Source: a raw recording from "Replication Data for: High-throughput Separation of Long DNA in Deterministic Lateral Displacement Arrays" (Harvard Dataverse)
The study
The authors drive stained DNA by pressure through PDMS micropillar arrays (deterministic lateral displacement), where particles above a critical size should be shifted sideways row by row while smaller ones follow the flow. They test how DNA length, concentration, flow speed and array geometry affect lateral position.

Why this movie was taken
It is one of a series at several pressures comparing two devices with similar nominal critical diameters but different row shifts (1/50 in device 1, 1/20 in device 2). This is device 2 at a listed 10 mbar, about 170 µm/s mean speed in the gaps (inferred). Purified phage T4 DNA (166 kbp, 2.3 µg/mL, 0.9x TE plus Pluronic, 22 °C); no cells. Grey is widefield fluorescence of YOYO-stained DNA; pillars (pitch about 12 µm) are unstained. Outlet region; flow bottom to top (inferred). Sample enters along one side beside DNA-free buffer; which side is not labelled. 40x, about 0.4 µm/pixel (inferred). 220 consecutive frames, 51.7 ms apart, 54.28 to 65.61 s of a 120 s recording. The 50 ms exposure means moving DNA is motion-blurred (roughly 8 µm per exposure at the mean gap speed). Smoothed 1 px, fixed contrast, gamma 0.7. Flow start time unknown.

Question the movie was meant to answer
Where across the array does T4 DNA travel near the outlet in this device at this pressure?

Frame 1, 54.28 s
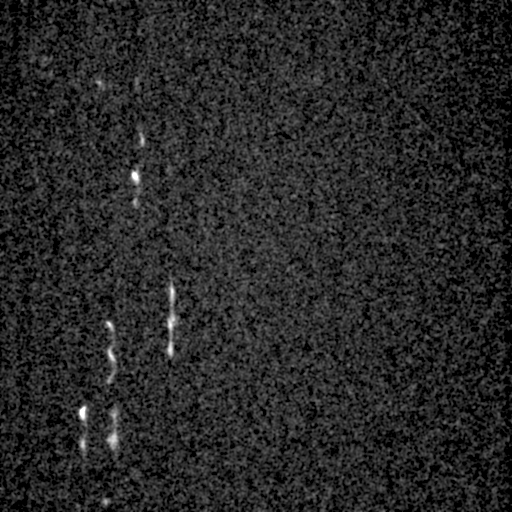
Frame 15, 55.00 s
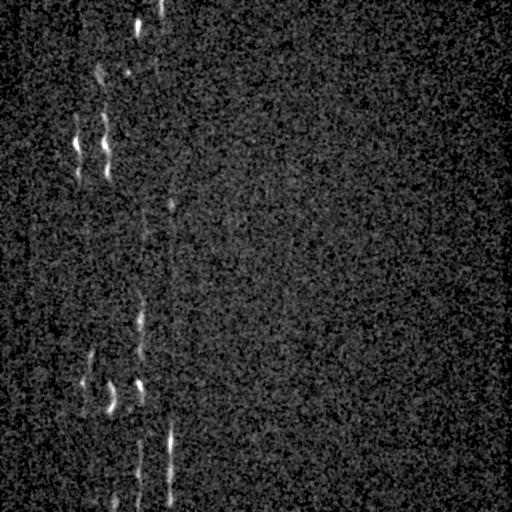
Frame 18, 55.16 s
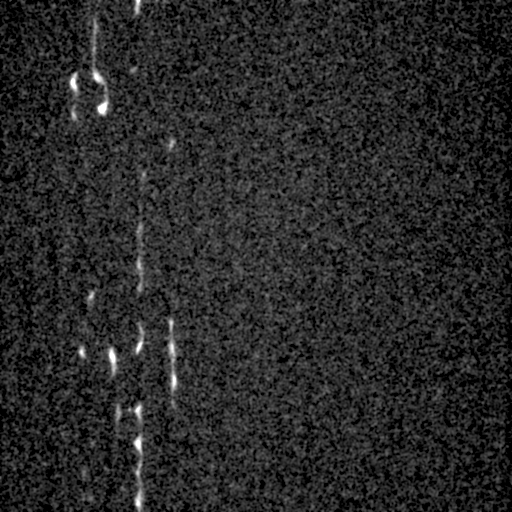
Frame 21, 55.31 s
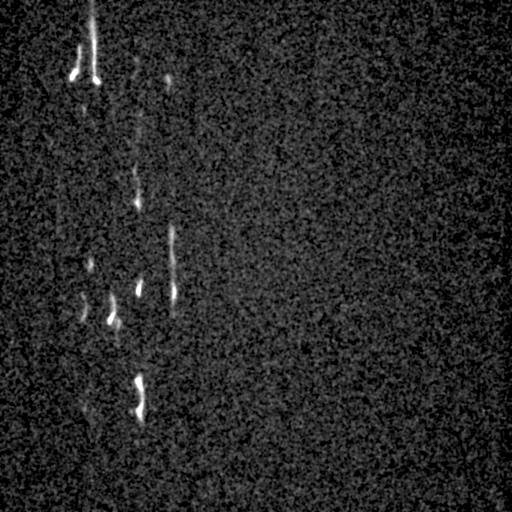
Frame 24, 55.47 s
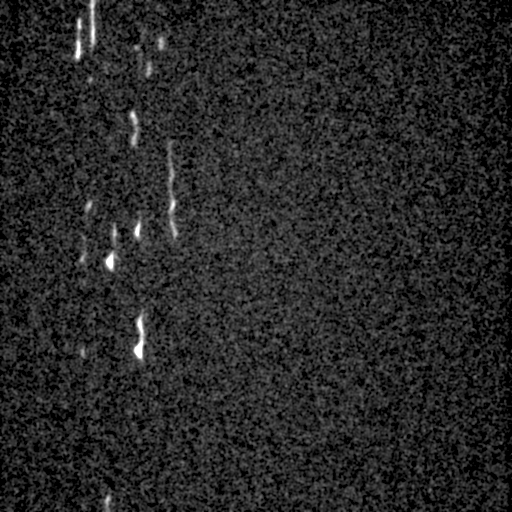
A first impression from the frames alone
Lane lean of about 1° resembles the 1/50 row shift of device 1 more than the 1/20 of device 2. Frames: molecules staying between the same pillar columns drifted under about 3 µm over 155 µm, and about 2 µm over ten rows (about 120 µm). Established geometry: a 1/20 shift should give about 8 and 6 µm (2.9°), while 1/50 gives about 3 and 2.4 µm (1.1°). Inference: the camera may be rotated, the array may be bent or modified near the exit (the columns appear to fan by 1-2°), or the device may be mislabelled. With 1/50, holding one lane over 14 rows would say almost nothing about bumping versus zigzag.

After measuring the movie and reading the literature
Last rows before the outlet lack common shift
The slight lean of the DNA lanes is not the shallow tilt of the other device: in this one chip region the last eleven or so pillar rows spread out to meet the exit channels without a common sideways step, while the few rows in view upstream of them step by close to the stated 1/20.

What could not be tested comes first: no mask design, brightfield image or upstream view of device 2 was available, and all three device 2 movies view one chip region.

The first reader saw that T4 DNA keeps to its lane near the outlet and that the lanes lean by about 1 degree, less than the 2.9 degrees of a 1/20 row shift. The measurement is right: six lanes lean 0.3-1.3 degrees.

The suggested resemblance to a 1/50 array is not supported. Pillars are visible in the temporal median and were fitted. Columns fan from +1.25 degrees at the left to -1.60 degrees at the right. Toward the outlet the column pitch grows 5% while row spacing stays constant, until two columns equal one outlet channel. The DNA travels in the left part of this fan, which is why its lanes lean left with the flow.

The stepping changes at one row. In the three steps between the lowest rows in view, 121 of 137 column-steps across the three movies lie beyond the midpoint between 1/50 and 1/20, and none is near zero. In the four steps above, only 15 of 183 do. The lower rows give 2.44-2.47 degrees, or about 1/21.7 of the pitch. Device 1, measured the same way, gives 1.14-1.16 degrees in 2 of 2 movies with the opposite handedness, so the method can see 1/50.

Some measurements go against the simplest version. Right-hand columns in the four middle steps still move about -0.57 pixels, near the 1/50 amount, while left-hand ones do not; 'unshifted' is true of the common step, not of each column. The shifted steps are larger on the right, and the period comes out slightly above 20. A small irregularity in row spacing is unexplained.

Averaging or excerpting did not produce the result: median and mean images of each third of the movie give -0.95 to -1.02 pixels in the lower steps and 0.03-0.11 in the middle ones. The pillars do not move, so projection is appropriate.

The best explanation is an exit section spread to meet the collection channels, with the sorting array beginning at the bottom of the frame. That it was designed is inferred; deformed PDMS could contribute.

The practical warning survives for a different reason: holding a lane here says little about bumping versus zigzag. Whether DNA changes lanes in the shifted rows is undecided, since two movies disagree.

The passages of the paper read do not mention this section; Figure S1 and Table S1 may. The nearest paper opened, PMC11506467, treats side walls. This is ordinary chip layout and a caution for reuse.

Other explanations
1. Mislabelled device, 1/50: about 2%. Against: 46 of 47 column means beyond the 1/50-1/20 midpoint in the shifted rows; device 1 leans the other way. For: right-hand columns in rows 0-4 step by about the 1/50 amount, but left-hand ones do not.
2. Camera rotation alone: about 1%. Rotation is 0.5-0.6 deg from rows, 0.1-0.4 deg from the side wall, and cannot make a fan.
3. Lens distortion or a fit bias: about 3%. Against: pitch changes across but not along the flow; features follow the rows when the image is offset about 11 px; template-free correlation over all columns gives -0.98, -1.21, -0.92 px/row.
4. PDMS bending or swelling: about 15% for the fan; it does not readily give a change of step at one row in all columns.
5. True N about 22 rather than 20: not excluded by three steps.

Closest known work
Nearest opened: PMC11506467 (passages). Same: array edges altered from the regular lattice, there to keep flow regular at side walls. Differs: side walls, not an exit fan-out. PMC9611613 (opened, passages): same data and nominal shifts; exit rows not described in what was read. PMC6915452 (abstract only): segments of different tilt, for sorting. Left as new: only a description of this chip's exit rows, an unremarkable layout matter. Nothing describing it was found in four searches.

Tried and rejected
Outlet-channel edges as rotation reference: too scattered. Device 1 wall angles: unreliable edge detection, lattice rows used instead. Lane changing in the shifted rows: a first counter failed on visible DNA. Repeated with a passing control (51 frames at a visible blob): in main, detections behind pillars per lane detection are 132/763 (17%) in the three shifted steps against 209/2436 (9%) in the ten above, but in the slow movie they are 3/752 in the shifted steps and concentrate at rows 2-4 (63/575), partly slow-moving or stalled blobs. Frames are not independent molecules and the movies disagree, so no claim is made. other4 rows -6 to 0 gave +1.22 deg, from 9 mostly left-hand columns, so it reflects the fan.

